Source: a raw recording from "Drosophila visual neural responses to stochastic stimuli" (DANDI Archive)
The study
The authors altered ion channel expression in single cell types of the fly's motion-detection circuit, imaged neurons while flies viewed visual stimuli, and asked how the timing of excitatory and inhibitory inputs sets the speed tuning of motion detection.

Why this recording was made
It is one of many recordings of Mi1, a medulla neuron that excites the light-edge motion detector T4, in control flies and flies with a channel knocked down. This living female Drosophila melanogaster has RNAi against the potassium channel slowpoke in Mi1. One panel shows GCaMP6f fluorescence (grey, brighter when calcium rises) in Mi1 neurons of the optic lobe, excited at 930 nm. The clip is the first 780 of 11577 raw frames, 4 averaged per frame: 195 frames, about 0.31 s apart, 0 to 59.69 s (using the stated 13 Hz; the series header says 3 Hz, taken to be an error). What was shown and when is not stored. Uniform flicker or horizontal stripes are probably stray stimulus light. Stored frames appear already motion-corrected, so black margins and jumps may occur; no bleaching correction. Light smoothing, fixed contrast, enlarged 2x; scale unknown, and orientation may be rotated or mirrored. The clip was not chosen for its content.

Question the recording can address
Does Mi1 calcium fluorescence change during the clip, and if so where, when and how uniformly across the field?

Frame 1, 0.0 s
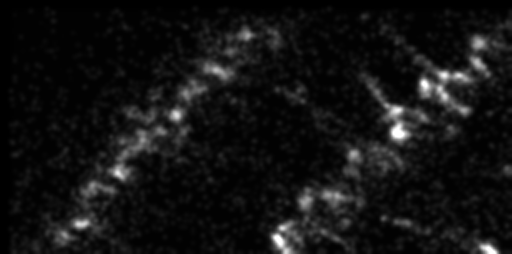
Mi1 neurons repeat once per column across the fly's medulla, so each one samples a single point in visual space. In published work, brightening makes the lamina neuron L1 release less glutamate, which relieves Mi1 of inhibition. Mi1 depolarizes, calcium enters its terminals, and it releases acetylcholine onto T4 dendrites in layer M10. Slowpoke is a calcium-activated potassium channel that normally helps repolarize neurons. Knocking it down could change the size or duration of Mi1 responses, and with them the timing of excitation reaching T4. One knockdown recording cannot show that without controls and stimulus times.

Here GCaMP6f picks out two roughly parallel bands of Mi1 arbors, one a fainter string of puncta and the other made of brighter, branched clumps. The spacing of the clumps suggests column-by-column arbors in two medulla layers, and the thin oblique processes near the brighter band are probably neurite shafts cut by the optical plane. Which band is the T4-facing M9/10 layer cannot be settled from this frame.

Fluorescence is already patchy, but the brightest spots may simply hold more sensor or membrane in focus. This frame is therefore a baseline for comparison, and does not show whether the cells are at rest or responding.

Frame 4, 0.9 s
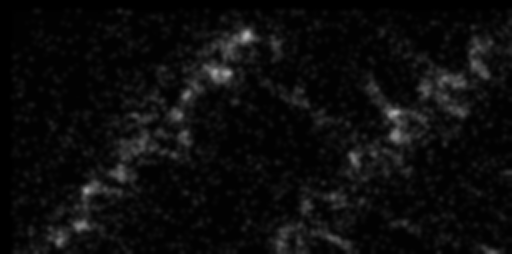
Calcium probably falls across the Mi1 population here, after a brief rise that differs between terminals. At 0.3 s the string of puncta brightens along its length, about 1.4- to 2.5-fold, while the other band is mixed: some terminals brighten nearly twofold, others hardly change, and part of a branched arbor near its upper end already dims. Both bands then fade through 0.6 and 0.9 s. Only the upper puncta return close to their starting level; the mid-string drops to roughly half of it and the branched arbors to between a quarter and just over half, so 0.0 s was probably not a resting baseline for either layer.

A shared change in light could drive many columns together, and GCaMP6f clears quickly enough to follow such a decline. The background stays dark, so no stray light marks a stimulus. These are the recording's first frames, and the onset of laser scanning or of the display could itself have excited the cells, though that is a guess. Arbor outlines vary between frames, so a small movement through the focal plane could add to the differences between terminals. With stimulus times unknown and no control here, this decay says nothing yet about slowpoke loss.

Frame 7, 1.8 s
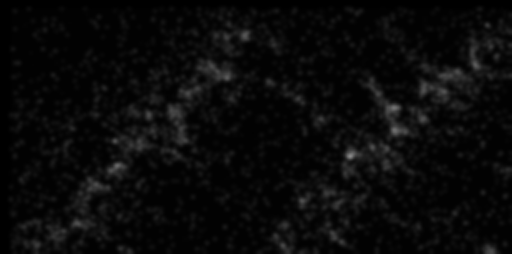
Mi1 calcium probably keeps falling and then settles at a low level, with the clearest drop now in the upper puncta of the string. They had held up until 0.9 s and lose a third to a half of their signal by 1.2 s; after that the string softens only a little more by 1.8 s. The mid-string and the branched arbors, which had already fallen, lose less, and the shaft entering one of the arbors stays visible. The two layers therefore end alike, each at about a third of its 0.0 s level.

A fast fall followed by a plateau is what GCaMP6f would show if calcium entry decreased and the terminals cleared what remained. Darkening could do this by raising L1's glutamate release and inhibiting Mi1, but adaptation after brightening would look similar. The arbors keep their general layout, which argues against gross loss of focus, though a small axial shift could still dim one layer more than the other.

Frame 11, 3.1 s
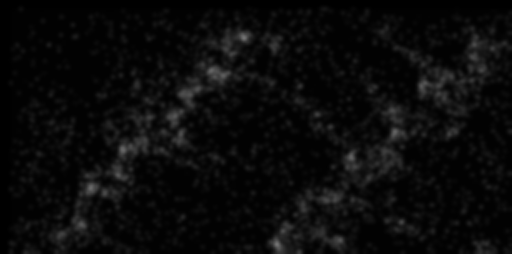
Mi1 calcium stays low across both layers until about 2.8 s, then probably begins a small recovery. By 3.1 s the average along the string is about a fifth above its low, with several puncta standing out more clearly, and arbors at the lower end of the other band have brightened slightly, while the uppermost branched arbor has not. A weak rise shared by several columns could mean that Mi1 is being released from L1's inhibition again, although it is far smaller than the transient at 0.3 s and the background gives no sign of a light change.

In the middle of the branched band, the bright spots change from frame to frame without a steady trend. The shaft entering that arbor dims by 2.2 s and then varies no more than photon noise would make so dim a process vary. Such flicker is therefore weak evidence for movement of the focal plane, and equally weak evidence for calcium changes in single neurites.

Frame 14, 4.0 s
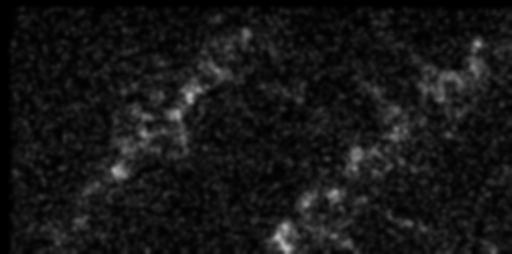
Light probably reaches the fly's eye at 4.0 s, and many Mi1 terminals begin to take up calcium in the same frame. Until then calcium stays low: the small recovery seen at 3.1 s is held but does not grow at 3.4 and 3.7 s, although thin shafts stand out a little more, including one running obliquely between the two layers, as expected of Mi1's columnar form with a neurite linking arbors at different depths.

At 4.0 s the space between neurons brightens too, probably from stray stimulus light, which adds to every arbor's signal without any calcium change. Once that shared increase is set aside, the lower branched arbors, the mid-string and the spot where the joining shaft meets the branched band are still about two to three times brighter than at 3.7 s. The string's lowest puncta and the uppermost branched arbor barely gain. An additive background cannot produce such a difference, so calcium is probably entering some columns as the screen brightens. In published work Mi1 responds to full-field light onset with a rapid transient (PMC6845231), and this looks like the start of one.

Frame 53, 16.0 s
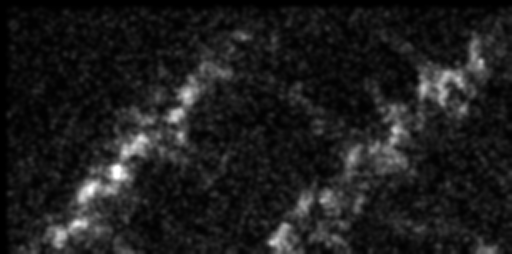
Mi1 now answers repeated pulses of light. Stray light is raised for 2 s in every 4, from 4.0, 8.0 and 12.0 s, and starts again at 16.0 s. Calcium peaks in most of the field 0.3 s into each pulse, at 4.3, 8.3 and 12.3 s, reaching three to five times its trough. It halves within about 0.6 s of the peak while the light is still on and bottoms out near 6.2, 10.5 and 14.5 s. In published work Mi1 answers full-field flashes with a transient that decays to a plateau within 2 s (PMC6845231); here little plateau is left, which could reflect adaptation or inhibitory feedback. The arbors keep their layout, so calcium explains these swings better than focus does.

Some terminals also rise in darkness. About 1 s after each pulse ends, the upper branched arbors and the string's lowest puncta begin to climb, and the upper arbor peaks at 7.7 s, before the second pulse. The lower branched arbors mostly wait for the light. No such climb preceded the first pulse, and the lowest puncta did not answer it. A delayed rebound after light-off is possible, as Mi1's published receptive field has a slow OFF component (PMC13211874), but a pattern whose light does not leak into the detector could do the same. Slowpoke's role remains untested without controls.

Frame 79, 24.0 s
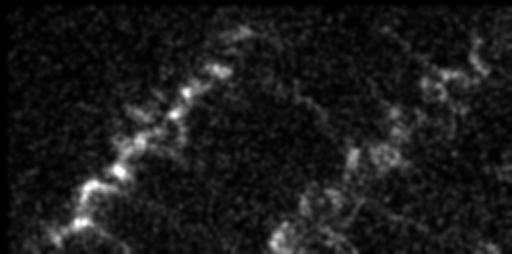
Mi1 calcium follows two more light pulses and the start of a third. It peaks at 16.3 and 20.3 s, 0.3 s after stray light reappears, falls to lows near 18.5 and 22.5 s, and is high again at 24.0 s as the next pulse begins. A 4 s cycle locked to light in both layers is what repeated flashes over a large part of the visual field would produce, with each onset relieving Mi1 of inhibition and the response then adapting within the 2 s pulse. The joining shaft stays visible at the trough, which argues against lost focus.

Timing within the cycle differs in the same way each time. The upper branched arbors recover first, in darkness, and the upper arbor is at its brightest by 15.7 and 19.4 s. The string's lowest puncta peak at 16.0 and 20.0 s, one frame before the mid-string, and have dimmed by 20.6 s. The mid-string and lower branched arbors make most of their rise as the light comes on. Columns therefore differ in how much they rise before the light, perhaps through rebound after light-off, different sensitivity or different receptive-field positions. At 24.0 s the upper arbor is dimmer than at 16.0 s, so its response varies while most peaks stay similar.

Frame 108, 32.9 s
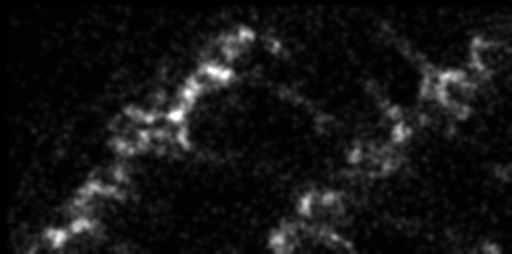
The light pulses end in this interval, and Mi1 activity changes character. Calcium peaks at 24.3 and 28.3 s, as in earlier pulses, and falls to lows near 26.5 and 30.5 s. Six full peaks from 8.3 to 28.3 s keep a similar size, so neither bleaching nor rundown is obvious. The pulse that began at 28.0 s ends at about 30 s, and the next, due at 32.0 s, does not appear.

Calcium rises anyway, in darkness. The upper branched arbors begin at 30.8 s and the string's lowest puncta are clear by 31.4 s, at about the same delay after light-off as in earlier cycles, so this early climb does not need the next pulse. The upper arbor is near its full level by 32.0 s, while the upper and middle string keep gaining until 32.9 s. What differs is the ending: the signal has neither the sharp peak nor the fall that light brought, and at 32.9 s most terminals are still well above their low. Upper and upper mid-string puncta now rival or exceed their 24.0 s brightness, but one lower mid-string punctum is less than half as bright. The fly has probably begun to see a different stimulus, one that leaks too little light to show here, though prolonged activity after the last flash is also possible.

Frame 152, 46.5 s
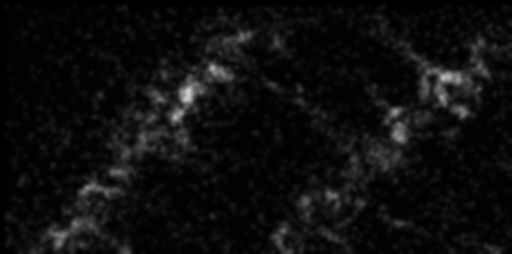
Mi1 columns are now active at different times, with no light pulses and no shared rhythm. The upper string stays bright from about 33 to 36 s, dips, returns at 38 s and then fades, while the lowest puncta decline steadily from 33.5 s. At 39 to 40 s one branched arbor and its shaft are bright. At 40.6 s calcium rises in the lower branched arbors, the mid-string and the shaft joining them, which fits neurites of the same columns being active in both layers.

A single column is probably active almost alone next: from 42.2 to 43.4 s one upper branched arbor and its attached shaft are intensely bright, while its immediate neighbour rises less and most other terminals sit low. The arbor loses about half its signal by 44.0 s, keeping its shape, so calcium entry followed by clearance explains this better than a focus shift. One Mi1 can evidently rise without most of its neighbours, as expected if light reached only its point in visual space. Spontaneous activity in that cell is also possible.

As that arbor settles, mid-string puncta climb gradually from about 45 s and are clearest at 46.5 s, with weaker gains in the lower branched arbors. They remain below 32.9 s. Slowpoke's contribution to the decay cannot be judged without controls.

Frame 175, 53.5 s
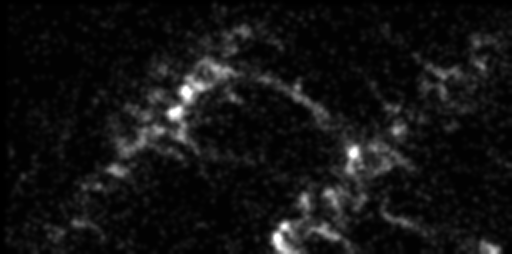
Calcium rises in different Mi1 columns at different times, so activity is shifting between cells more than rising in all of them together. Parts of the mid-string are active at 47 to 48 s. The upper branched arbors are then moderately bright from 49.5 to 51.7 s, with their neighbours peaking near 51 s, and fade. A punctum low in mid-string peaks around 52.0 to 52.6 s, while its upper mid-string neighbours are strongest at 52.6 to 52.9 s. By 53.5 s upper mid-string, the shaft leaving it and a spot where that shaft meets the branched band are bright together, as expected if calcium is raised throughout one Mi1. The shaft's sudden continuity may also reflect a better-aligned focal plane.

Lower branched arbors brighten from 52.6 s while upper ones dim, an opposite change that bleaching or uniform light cannot explain. Local contrast reaching each column's inputs is likelier. The string's lowest puncta, which took part in every light pulse but the first, stay dim throughout the interval. Columns that answered the flashes together therefore no longer share a drive, which favours irregular, spatially patterned stimulation over a repeating full-field one.

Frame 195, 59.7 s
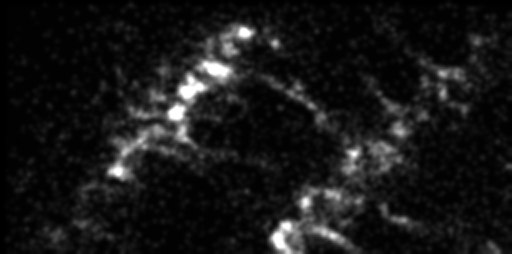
Mi1 columns again take turns. Calcium falls along the string and in the lower branched arbors after 53.5 s, just as the upper branched arbor and its shaft brighten; that arbor peaks at 55.1 s, as bright as at 43 s, and has lost more than half its signal by 56.3 to 56.6 s, leaving most terminals low. The string then climbs slowly from about 58.2 s: a lower mid-string punctum leads at 58.8 s and its upper neighbour follows at 59.1 s. At 59.4 s calcium jumps within one frame, and by 59.7 s the middle and upper string and the lower branched arbors are intensely bright while the upper arbor and the lowest puncta are dim.

The 53.5 s pairing of mid-string with lower branched arbors therefore recurs, and the oblique shafts that run between them brighten at the same moments. This is the layout expected of Mi1 neurites crossing the medulla, so the pairing probably reflects the same or adjacent columns seen at two depths. The upper arbor's shaft leads away from this group, so its partner terminals probably lie at or beyond the top of the field, and it can follow a different point in visual space. Each shaft brightens with its own arbor, which favours calcium over a changing focal plane. Mid-string puncta match or exceed their brightness around 53 s, arguing against rundown. Across the clip, Mi1 fluorescence changes strongly but unevenly, and slowpoke's effect remains untested.

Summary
Each Mi1 neuron carries light-increment signals from one visual column to T4. In published work, brightening relieves Mi1 of inhibition; glutamate from L1 is central, but GABA receptors contribute too (PMC6845231). GCaMP6f follows Mi1 calcium here in two arbor layers joined by thin shafts.

The clip has two phases. After a brief transient at 0.3 s with no stray light, seven pulses of stray light, 2 s on and 2 s off, run from 4 to 30 s. Calcium peaks 0.3 s into each (4.3 to 28.3 s), most peaks reaching about five times the trough, and falls back within the pulse. Published Mi1 responses to full-field flashes are also transient, so these are probably flashes. The upper branched arbors and the string's lowest puncta also climb in darkness, from about 1 s after light-off.

After 30 s the pulses stop and columns diverge. The upper string stays bright from about 33 to 36 s, lower branched arbors and mid-string rise at 40.6 s, one upper arbor stands out at 42 to 43 and 55 s, and mid-string with lower branched arbors is bright around 53 and 59.4 to 59.7 s.

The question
Yes, Mi1 fluorescence changes strongly in both layers, and the movie shows where and when. Uniformity depends on the phase. During the pulses nearly all sites swing together (mean correlation between sites about 0.7), though unequally in size and in how much they rise before the light. Later, synchrony drops (about 0.2) and some groups oppose each other: the upper arbor is bright at 43 and 55 s when mid-string is low, and dim at 53.5 and 59.7 s when mid-string is bright.

Opposite changes in neighbours rule out uniform stray light or bleaching as the full explanation. Sideways drift is small; small axial shifts cannot be excluded. The stray light marks the pulses, but the pattern shown, especially after 30 s, and any effect of slowpoke knockdown cannot be determined.

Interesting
1. Mi1 activity changes from a 4 s, light-locked rhythm to irregular, column-specific episodes when the pulses end near 30 s. The clip is the start of the recording, so flashes probably preceded a patterned or stochastic stimulus. Five clips from other flies, control and knockdown, mostly taken later in their recordings, lack the rhythm. I am confident of the change and fairly confident of the cause. Stimulus logs would test it.

2. Mid-string and lower branched arbors rise together, with the shafts between them, while the upper arbor falls (53.5 and 59.7 s). They are probably two depths of the same or adjacent columns; the upper arbor and the lowest puncta probably have partners outside the field. I am fairly confident of the pairing, less of which cell is which. Single-cell labelling with receptive-field mapping would test it.

3. Some terminals rise in darkness about 1 s after light-off, and the climb recurs after the last pulse, with none before the first. In published flashes Mi1 calcium returns to baseline at light-off (PMC13211874), so this could be a rebound, perhaps altered by slowpoke loss, or a response to stimulus light that does not leak into the detector. Confidence in the event is high, in any cause low. Measured light steps in knockdown and control flies would separate these.

